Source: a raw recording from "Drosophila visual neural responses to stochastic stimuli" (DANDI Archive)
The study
The authors image neurons of the motion-detection circuit in the optic lobe of living fruit flies during visual stimulation. They alter ion channel expression in single cell types and ask how the timing of excitatory and inhibitory inputs relates to the speed tuning of the direction-selective T4 and T5 cells.

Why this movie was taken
It is one of many recordings collected to measure response dynamics of individual cell types, with and without manipulation; nobody chose it for what it shows. This female fly carries RNAi against the potassium channel slowpoke in Tm3, a medulla neuron that excites T4. Tm3 expresses GCaMP6f, which brightens as calcium rises. Two-photon imaging, 930 nm excitation; one fluorescence panel. The clip runs 0 to 59.69 s in 195 frames (about 0.31 s each), each averaging 4 raw frames, so faster changes are blurred. Times assume the stated 13 Hz; a series header says 3 Hz, taken to be an error. What stimulus was shown, and when, is not stored. Stripes or uniform flicker are probably stray stimulus light. Stored frames appear motion-corrected, so black margins and jumps may occur. 1 px smoothing, fixed contrast, enlarged 2x, no bleaching correction; scale not recorded; orientation may be rotated or mirrored.

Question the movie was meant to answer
How does calcium fluorescence in Tm3 neurons with slowpoke RNAi vary over time during a visual stimulus session?

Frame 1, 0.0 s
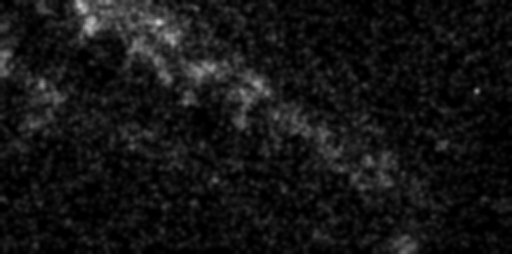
Tm3 neurons carry brightness-increase (ON) signals through the columns of the medulla. In other work, each gets strong input from the lamina neuron L1, which releases glutamate that inhibits it. A brightening hyperpolarizes L1 and lifts that inhibition, and GABAergic and indirect glutamatergic pathways help, because Tm3 keeps its ON response when it alone loses the glutamate receptor [PMC6845231]. The depolarized cell then takes in calcium through voltage-gated channels and releases acetylcholine onto T4 dendrites in layer M10, one of the fast excitatory inputs from which T4 computes motion direction. Slowpoke is the BK potassium channel, opened by depolarization and calcium together, and normally helps repolarize the cell. Knocking it down might therefore prolong or enlarge calcium responses, although feedback and compensation could do otherwise, and this clip contains no control fly.

At this moment the Tm3 arbors hold low to moderate calcium: GCaMP6f fluorescence is dim and only modestly above noise. The labelled neurites form a broken diagonal band of patches, probably the arbors of neighbouring columns within one medulla layer, perhaps the M9–M10 terminals. Fainter patches beside the band could belong to another layer. The patches toward one end of the band are brighter, but one frame cannot separate higher calcium from more indicator, denser neurites or better focus. Whether any arbor is responding to light must come from its changes over time.

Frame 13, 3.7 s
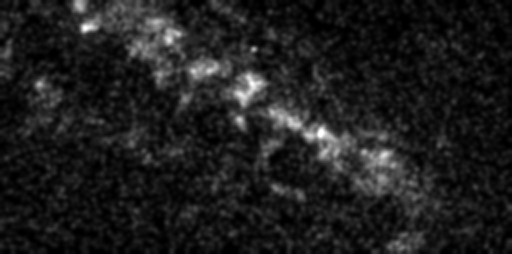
Tm3 arbors in the middle of the band and toward its initially dim end raise their calcium. They stay dim until about 1.2 s, climb to a first peak near 2.2 s, fall back by 2.5 s, then rise and dip once more and are bright again at 3.7 s. Arbors next to the other end brighten from about 2.8 s, but those at that end itself change much less, so the original brightness gradient has largely levelled out and was not simply fixed by indicator amount or neurite density.

Because medulla columns map visual space, this regional rise could mean that one part of the visual field brightened, releasing those Tm3 cells from inhibition driven by L1 and letting calcium in. The dips and renewed rises probably reflect repeated depolarizations, with GCaMP6f's decay over hundreds of milliseconds bridging them. Slowpoke loss might prolong each response, but this cannot be judged here. Fine processes beside the band brighten in step with the middle arbors, so they probably carry calcium too, although a slight focus shift may contribute.

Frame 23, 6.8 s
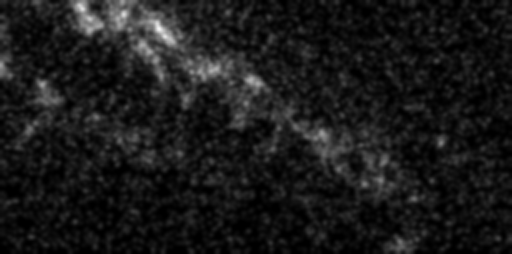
The two ends of the Tm3 band now peak and clear at different times. Arbors in the middle and toward the initially dim end dip at 4.3 s, recover by 4.6 s and stay high past 5.2 s. One compact middle group, perhaps boutons, reaches its peak at 5.5 s, and by 6.8 s the whole stretch is dim. The opposite end brightens modestly between 4.3 and 4.9 s, overlapping that recovery, then loads more calcium at 6.2–6.5 s while the rest is clearing. By 6.8 s it is fading too, but it is again the brighter end.

The exchange at 6.2–6.5 s argues against uniform flicker or bleaching. Columns viewing different parts of space were probably lit at different times, L1's inhibition lifting in one group as it returned in the other, while calcium extrusion cleared the earlier signal. The drop and recovery within about a second show that slowpoke knockdown does not lock these cells into high calcium. However, at 6.8 s the brighter end resolves into elongated strands, so focus or tilt may contribute.

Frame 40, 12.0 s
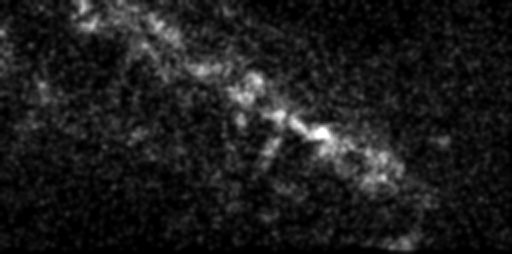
Tm3 arbors in the middle of the band and toward its initially dim end rest for about four seconds, then start a new calcium response. Their fluorescence is back to a faint haze by about 7.4 s and stays there through 11.4 s, so extrusion keeps ahead of entry even with slowpoke knocked down. They rise at 11.7 s, and by 12.0 s a chain of varicosity-like spots in the middle is at least as bright as in the first response, while arbors farther along rise too. A side process running away from the band lights up with them, perhaps a Tm3 neurite linking layers, as though depolarization reached more than the terminals.

Arbors at the opposite end fade to a resting level after 6.8 s and do not change at 12.0 s, so the two ends do not always trade levels. A local brightening releasing these columns from L1's inhibition is again likely. The tissue barely moves in the plane, and the broad, one-sided rise favours calcium over a focus change.

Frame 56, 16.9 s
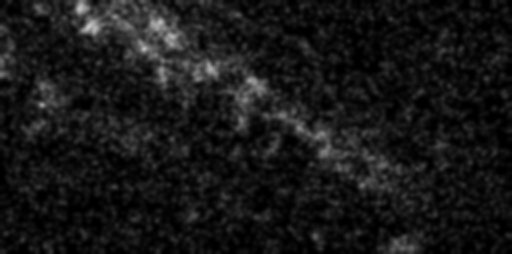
Tm3 arbors in the middle of the band clear one calcium load and take on another. The spots that were brightest at 12.0 s have faded to haze by 12.9 s, so slowpoke knockdown still allows a fall in under a second. Patches nearer the opposite end brighten from 12.6 s and peak at 14.2 s, when the opposite end itself and the faint patches beside it also rise. The middle chain partly recovers by 13.5 s and peaks just afterward, at 14.5 s, with the same varicosities standing out as before. It drops by 15.1 s, recovers partly at 15.4–15.7 s, keeps one compact bright spot at 16.0 s, and by 16.9 s calcium is low.

The same sites probably respond repeatedly as local brightening lifts L1's inhibition, and the stagger might mean that neighbouring columns were lit in turn. Forked neurites near the opposite end stand out at 14.2 and again at 16.0 s, so focus could exaggerate some of the brightness. Focus alone is insufficient: at 16.0 s the fork is visible, yet much of the chain is dimmer than at 14.5 s. The side process fades, recovers and fades again with the middle chain, which supports the idea that it shares the arbors' depolarization.

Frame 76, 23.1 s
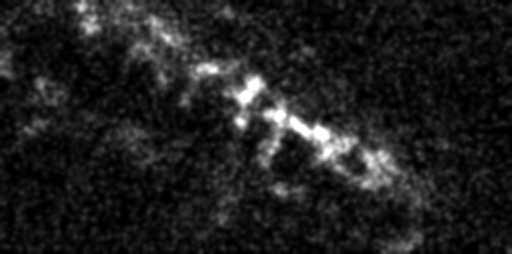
Tm3 arbors in the middle of the band rest for about four seconds, then load calcium in two steps and drive the middle chain to its highest level so far. GCaMP6f stays low through 21.2 s. By 22.2 s the middle varicosities are bright, while arbors toward the initially dim end have begun rising in the same frames but remain dimmer. Both fall back at 22.5 s, then by 23.1 s both are much brighter. The opposite end changes little, so this is not a global brightness change.

Local brightening probably lifted L1's inhibition in both groups, and the dip suggests two successive depolarizations rather than one steady accumulation of calcium. Reduced BK repolarization could enlarge such a response, but without a control that is a guess. A similar pause preceded the 12.0 s response, which may hint at a repeating stimulus.

The side process brightens with the chain, and a faint patch appears beyond it, again suggesting that depolarization reaches neurites outside the terminals. Sharper structure suggests focus may add to the rise.

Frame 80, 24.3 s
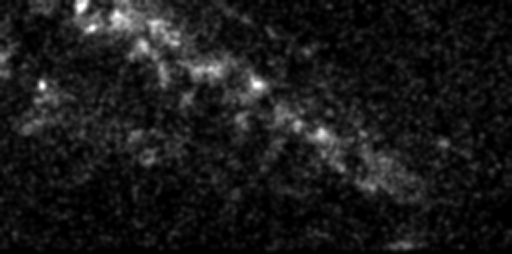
Tm3 arbors in the middle of the band and toward the initially dim end now clear their largest calcium load, in two stages. GCaMP6f fluorescence falls noticeably by 23.4 s, but the main varicosities stay bright through 24.0 s, then collapse by 24.3 s to haze with two compact spots. Simple clearance should be fastest at first and then slow, so some calcium entry probably continued until L1's inhibition returned and extrusion took over. Reduced BK current could prolong that entry, but the response still ends in just over a second.

The side process and the patch beyond it fade earlier than the brightest varicosities. Their thin neurites may clear calcium quickly, or simply have started with less.

Arbors at the opposite end brighten modestly at 23.7 s and again at 24.3 s, as the middle collapses, resembling the exchange at 6.2–6.5 s. That would fit light reaching different columns. New strands sharpen there, so tilt may contribute, but the tissue hardly shifts in the plane and the middle's fall is shared by several structures around it, which favours a real drop in calcium.

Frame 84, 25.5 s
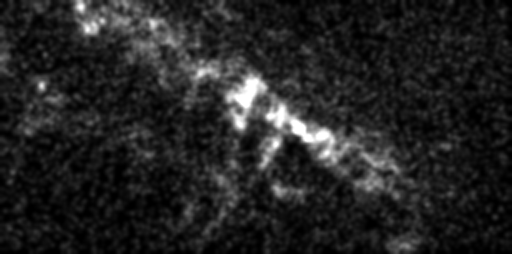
Tm3 arbors at the opposite end of the band take up calcium first, then those in the middle. The opposite end peaks at 24.9 s while the middle is still haze. By 25.2 s the middle varicosities are rising, and by 25.5 s they are intensely bright while the opposite end has dimmed. Light probably reached these columns in turn, lifting L1's inhibition from one group as it returned to the other. The middle refills about a second after its collapse, so slowpoke knockdown does not impose a long recovery, and the four-second pauses cannot be a refractory period that every response needs.

Faint patches beside the opposite end brighten with it at 24.9 s. At 25.5 s, the side process, the patch beyond it and fainter neurites beside the middle are active instead. This matched shift suggests neurites of the same columns in another medulla layer. Tilt could mimic part of it, since strands sharpen, but the middle's rise is too strong for focus to be the likeliest sole cause.

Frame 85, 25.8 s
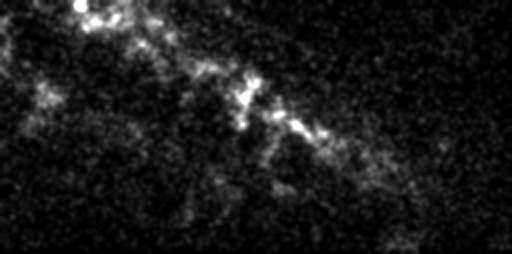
Tm3 arbors in the middle of the band begin clearing calcium within about 0.3 s of their peak, while those at the opposite end load it again. The middle varicosities shrink to bright cores, and arbors toward the initially dim end fade to haze. At the opposite end, a cluster of spots brightens together with the separate patch beside it. L1's inhibition has probably returned to the middle columns and lifted from the others, so extrusion outpaces entry in one group as channels open in the other. Slowpoke knockdown does not prevent this prompt turn.

The side process and the patch beyond it lose proportionally more signal than the brightest varicosities, as they did after the 23.1 s response. Thin neurites may clear calcium faster, although display saturation could hide some of the varicosities' fall. The patch beside the opposite end again follows its neighbours, which supports matched columns in two layers. A slight tilt could still contribute to such opposite changes.

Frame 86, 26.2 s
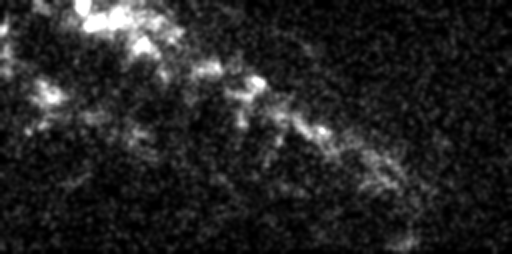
Tm3 arbors at the opposite end of the band keep loading calcium, while those in the middle go on clearing theirs. The cluster that began rising at 25.8 s now saturates the display, so its peak cannot be judged, and a neighbouring arbor nearer the middle goes from faint to intensely bright in about 0.3 s. Light has probably recruited more columns on this side, lifting L1's inhibition so that calcium entry outruns extrusion. BK loss could enlarge such a rise, but nothing here isolates that effect.

The separate patch beside this end brightens too, and fainter patches emerge in a row roughly parallel to the band. That strengthens the idea of a second Tm3 layer whose arbors are active with their own columns.

In the middle, most varicosities shrink further, and the side process and the patch beyond it lose about a third of their signal but remain visible. Arbors toward the initially dim end brighten slightly and show fine strands, so they may be starting a small response of their own, although a small focus change could sharpen them. Focus is unlikely to explain so strong a rise at the opposite end.

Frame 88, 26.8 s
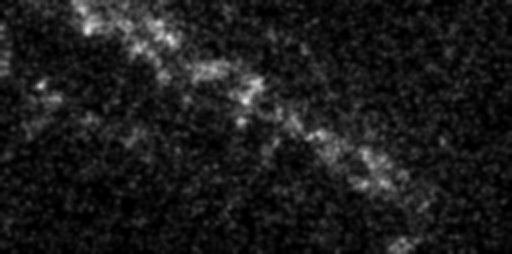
Tm3 arbors at the opposite end of the band now clear the calcium load that saturated the display at 26.2 s. Most of the cluster falls sharply by 26.5 s, leaving one small, very bright core that dims by 26.8 s. The neighbouring arbor that lit up so abruptly loses about half of its response in 0.3 s and is near rest by 26.8 s. L1's inhibition has probably returned, closing calcium channels while pumps and buffers remove what entered. So brief a peak gives no sign that slowpoke knockdown stretches the response. The drop is near the speed at which GCaMP6f can report a fall, so slight tissue movement may exaggerate it.

The separate patch and the faint row beside this end dim over the same frames, further support for matched arbors in two layers. The middle varicosities keep fading more gradually, while arbors toward the initially dim end peak slightly at 26.5 s and are falling by 26.8 s. No group takes over strongly, so this response ends without the full exchange seen earlier.

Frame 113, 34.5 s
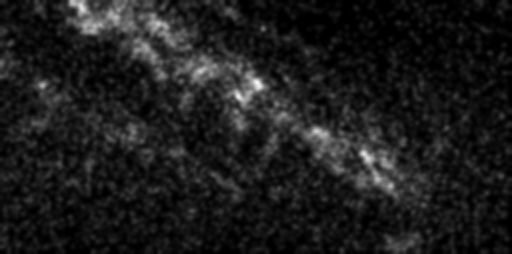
Tm3 arbors in the middle of the band and toward the initially dim end rest again, then enter another active phase that reaches both ends. Their GCaMP6f signal is near background from 27.4 through 31.4 s, while the opposite end dims only modestly. By 32.0 s two neighbouring middle varicosities are saturated and the arbors beyond them have risen, and a different part of the middle brightens at 32.6 s. At 33.5 s the opposite end, the separate patch and the faint row light up together, and so do arbors toward the initially dim end, while the earlier middle varicosities fade. The opposite end drops within about 0.3 s, but strands toward the initially dim end still stand out at 34.5 s. Local brightening probably lifted L1's inhibition from several column groups in turn, though focus may sharpen the strands.

Clear rises after rest have now begun near 1.5–1.8, 11.7, 21.8 and 31.7 s, about ten seconds apart. The dark background away from the labelled tissue also wavers above and below its resting level during the active phases and is steadier between them, as stray screen light would. Other Tm3 recordings in this dataset, including two control flies, alternate with nearly the same period. A repeating stimulus, rather than an internal rhythm, therefore probably sets the phases. Slowpoke knockdown still lets calcium return to a low baseline each cycle.

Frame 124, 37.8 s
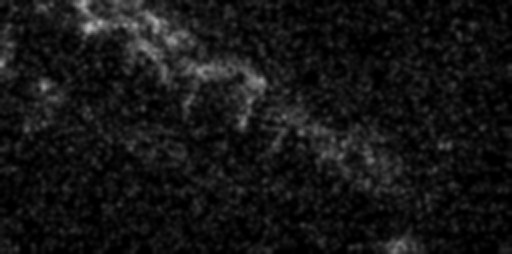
Tm3 arbors in the middle of the band and toward the initially dim end wind down to rest, with only weak, brief recoveries on the way. Middle varicosities and a short process below them are still raised at 35.1 s. They weaken by 35.7 s, partly recover around 36.3–36.6 s, and are low by 37.2 s. The strands toward the initially dim end fade to haze. Calcium extrusion probably now outpaces entry as L1's inhibition dominates. The previous active phase also faded near 27 s, so this timing fits the roughly ten-second cycle and again shows no lasting calcium elevation with slowpoke knocked down.

The opposite end rises briefly at 36.0–36.3 s together with the faint row, then settles at its usual moderate level, restoring the original gradient. Because that gradient returns in quiet phases, indicator level, neurite density or tonic calcium probably sets it.

Several thin processes, spaced along the band and pointing toward the fainter row, remain visible at 37.8 s despite low calcium. When the rest frames from 37.2 s are averaged, one can be followed from the arbors near the opposite end to the row, which supports Tm3 neurites linking two layers. Their visibility at rest also means that seeing a process is not by itself a sign of activity.

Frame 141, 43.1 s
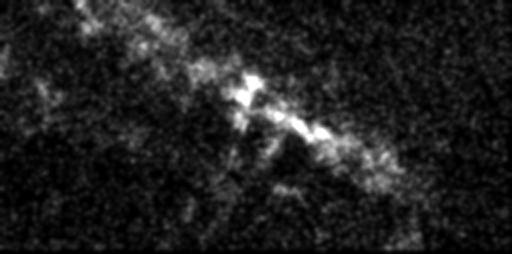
Tm3 arbors in the middle of the band rest for about four seconds, then start a strong calcium response on schedule. GCaMP6f stays near background through 41.2 s and is clearly up by 41.8–42.2 s, about ten seconds after the previous onset. This fifth evenly spaced rise makes a repeating stimulus more likely, although an internal rhythm is not excluded by timing alone.

At 42.2 s one varicosity is by far the brightest, with weaker signal on either side. The signal falls back at 42.5 s, then by 43.1 s the whole middle chain is intensely bright, and arbors toward the initially dim end rise more modestly. Local brightening probably releases these columns from L1's inhibition twice in quick succession, with the second depolarization bringing in far more calcium. The same rise, dip and larger rise marked the response at 22.2–23.1 s. The opposite end hardly changes, much as then.

The side process and the patch beyond it again strengthen with the chain. The process was faintly visible at rest, but is now brighter than then, so calcium probably contributes. The image edge shifts at 43.1 s, so focus may too.

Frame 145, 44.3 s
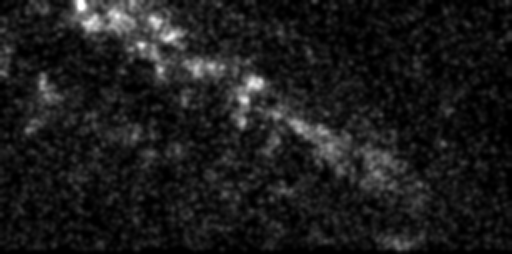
Tm3 arbors in the middle of the band hold their calcium for about another second, then clear it abruptly, while those at the opposite end respond briefly. GCaMP6f in the middle varicosities dips at 43.4 s, partly recovers at 43.7 s, stays high at 44.0 s and falls sharply by 44.3 s. Calcium entry was probably renewed until L1's inhibition returned, so the delayed fall need not reflect BK loss.

At 43.7 s the opposite end, the separate patch and the faint row beside it brighten together, again fitting matched arbors in two layers. The middle stays active then, so the two groups can overlap rather than simply alternate. A forked neurite also sharpens, so focus may exaggerate this rise.

Onset, dips, opposite-end brightening and collapse come almost exactly 20 s after the same steps at 22.2–24.3 s, which could mean a repeated stimulus sequence. The match is imperfect: the opposite end rises far more at 43.7 s than it did at 23.7 s, and it brightened again at 24.3 s but is fading at 44.3 s.

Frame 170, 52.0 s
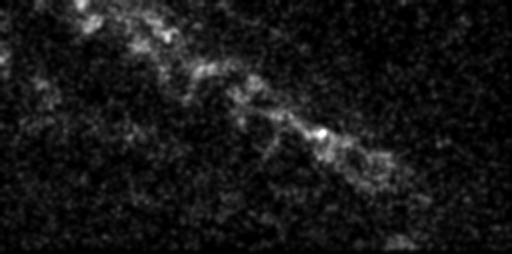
Tm3 arbors in the middle of the band and toward the initially dim end take up calcium in a series of shrinking rises, rest, then begin another response on schedule. The middle varicosities and side process recover strongly at 44.6 s, just 0.3 s after the collapse, then again more weakly at 45.5 and 46.2 s. The 45.5 s rise comes 20 s after the strong refill at 25.5 s but is clearly smaller, so the sequence or the response varies between cycles. GCaMP6f falls by 46.8 s and stays near background from 47.4 to 51.7 s, as L1's inhibition probably dominates and extrusion clears the load.

By 52.0 s one varicosity stands out and arbors on both sides rise modestly, making six onsets about ten seconds apart. The opposite end fades after 44.3 s and changes little at this onset. A repeating local stimulus remains the likeliest driver, and slowpoke knockdown still permits a low baseline each cycle.

The side process shows during the rises and at 52.0 s but is nearly lost at rest, which again favours calcium there, although looped strands sharpen at 52.0 s, so focus may contribute.

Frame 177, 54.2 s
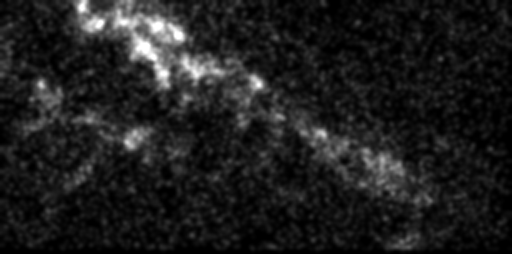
Tm3 arbors in the middle of the band largely finish a short calcium response, then those at the opposite end load calcium abruptly. The middle varicosities are bright from 52.3 to 52.9 s and well down by 53.5 s, so strong entry probably lasted about a second before L1's inhibition returned and extrusion won. They stay at about twice their resting level, so some entry may continue. The bright part is briefer than the 22.2 and 42.2 s responses, and again shows no obvious prolongation with slowpoke knocked down.

The opposite end stays quiet until 53.8 s, then brightens strongly by 54.2 s, together with the separate patch and the faint row beside it. That further supports matched arbors in two layers, although sharper strands suggest focus adds something. The opposite end also rose strongly about 1.5–2 s after the onsets near 12, 32 and 42 s, but later in the first and third cycles, so the stimulus often, though not always, reaches these columns in a similar order. Here a low gap separates the two responses.

At 52.3 s the side process can be followed well away from the band, strengthening the idea of a Tm3 neurite linking layers.

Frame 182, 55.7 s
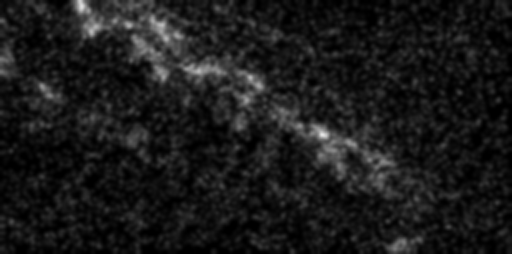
Tm3 arbors at the opposite end of the band hold their calcium load for about 0.3 s, then clear it quickly at first and more slowly afterward. The brightest clusters are little changed at 54.5 s, lose much of their GCaMP6f signal by 54.8 s and decline more gradually to low levels by 55.4–55.7 s. Such a slowing fall is what extrusion and indicator decay should produce once L1's inhibition returns and entry stops, unlike the delayed collapse at 24.3 s. Display saturation could hide some of the early fall. Again, slowpoke knockdown leaves no obvious lasting calcium tail.

The separate patch and faint row follow the same course, continuing to support matched arbors in two layers.

Arbors in the middle and toward the initially dim end change little, apart from a slightly brighter middle spot at 55.7 s. They show no strong refill like that at 25.5 s or even the weaker one at 45.5 s, so either the stimulus or the response varies between cycles.

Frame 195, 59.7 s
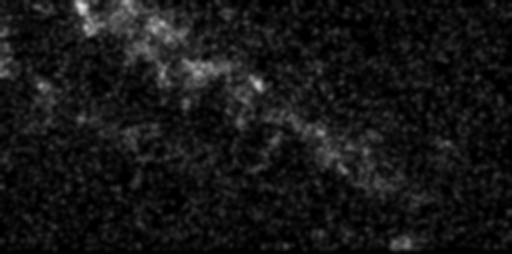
Tm3 arbors along the band settle into another quiet phase after one last, modest response at the opposite end. The arbors between that end and the middle brighten slightly at 56.0–56.3 s. The opposite end follows at 56.9 s, with a thin process standing out and the separate patch rising too, then falls within about 0.3 s and is at rest by 57.8 s. Local brightening may have briefly lifted L1's inhibition there, although the sharpened process means focus could account for part of so small a rise.

The middle and initially dim end sink to haze by about 57.5 s and stay low, as extrusion outpaces entry. Quiet phases began at similar points in earlier cycles, so this fits the ten-second rhythm, but the clip ends before the next onset, due near 62 s.

A thin process beside the middle is faintly visible at 59.7 s despite low calcium, so visibility alone is weak evidence of activity there. Slowpoke knockdown again leaves no lasting elevation, but without matched control responses its effect on response size or duration remains unknown.

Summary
Tm3 neurons carry brightness increases to T4. In other work, an ON step hyperpolarizes L1, lifts its glutamatergic inhibition and, with help from GABAergic pathways, depolarizes Tm3 [PMC6845231]; the calcium that enters drives acetylcholine release. Here, with slowpoke knocked down, Tm3 arbors alternated between active and quiet phases of about five seconds each. Arbors in the middle of the band, often with those toward the initially dim end, took up calcium from near rest at about 1.5–1.8, 11.7, 21.8, 31.7, 41.8 and 52.0 s. The opposite end peaked later in each phase (6.5, 14.2, 24.9 and 26.2, 33.5, 43.7, 54.2 s), about 2 s after onset in four cycles but later in the first and third, so light probably reached different columns at different times. The largest responses filled the middle chain at 23.1, 25.5 and 43.1 s, and the opposite end at 26.2 and 43.7 s. Most loads cleared within about a second, by extrusion once entry stopped, and the middle returned near background for several seconds in each complete cycle and again at 59.7 s. Small focus shifts may have exaggerated some peaks, but the tissue hardly moved in the plane.

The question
The movie answers this partly. Tm3 calcium fluorescence varies strongly, locally and repeatedly: onsets come about every ten seconds, and neighbouring column groups respond at different times. Compare low signal at 0.0 s, the active middle at 23.1 s, the active opposite end at 26.2 s, the middle's collapse at 44.3 s and rest at 59.7 s. Response size and sequence vary between cycles. Resting level showed no lasting rise or decline. The stimulus record is missing, but the dark background wavers above and below its resting level mainly during active phases, as stray screen light would, and two control flies in the same dataset cycle with nearly the same period. Stimulus timing therefore probably sets the rhythm; which light reached which column is inference. At the end of active phases the signal fell no more slowly here than in those two controls, but single recordings of differing planes cannot measure the effect of slowpoke knockdown. Frame averaging, GCaMP6f kinetics, display saturation and focus limit judgments of amplitude and duration.

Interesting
First, onsets recur every ten seconds, yet the pattern within each active phase differs: the refill at 25.5 s is weaker at 45.5 s and none as strong occurs near 55.7 s. Varying stimuli, adaptation or behavioural state could explain this. I am sure of the rhythm and fairly sure that the stimulus sets it, but unsure why the details vary. Identical logged stimuli, with darkness trials and locomotion tracking, would separate these.

Second, patches beside the opposite end rise and fall with it (26.2, 33.5, 43.7, 54.2 s) and a side process with the middle (23.1 s), while neither follows the other group. Averaged rest frames show a thin process running from the opposite-end arbors to the faint row. They are probably Tm3 neurites of the same columns in another layer. Confidence is fairly good, because an isolated spot away from the band stays steady throughout, which argues against a general brightness change. Sparse labelling, volumetric imaging and a calcium-insensitive red marker would test it.

Third, after 23.1 s the side process dims before the brightest varicosities, which stay bright until 24.0 s. Thin neurites might clear calcium faster or have different channels. Confidence is low, given saturation and unequal starting signal. Faster, unsaturated imaging in knockdown and control flies would test this.

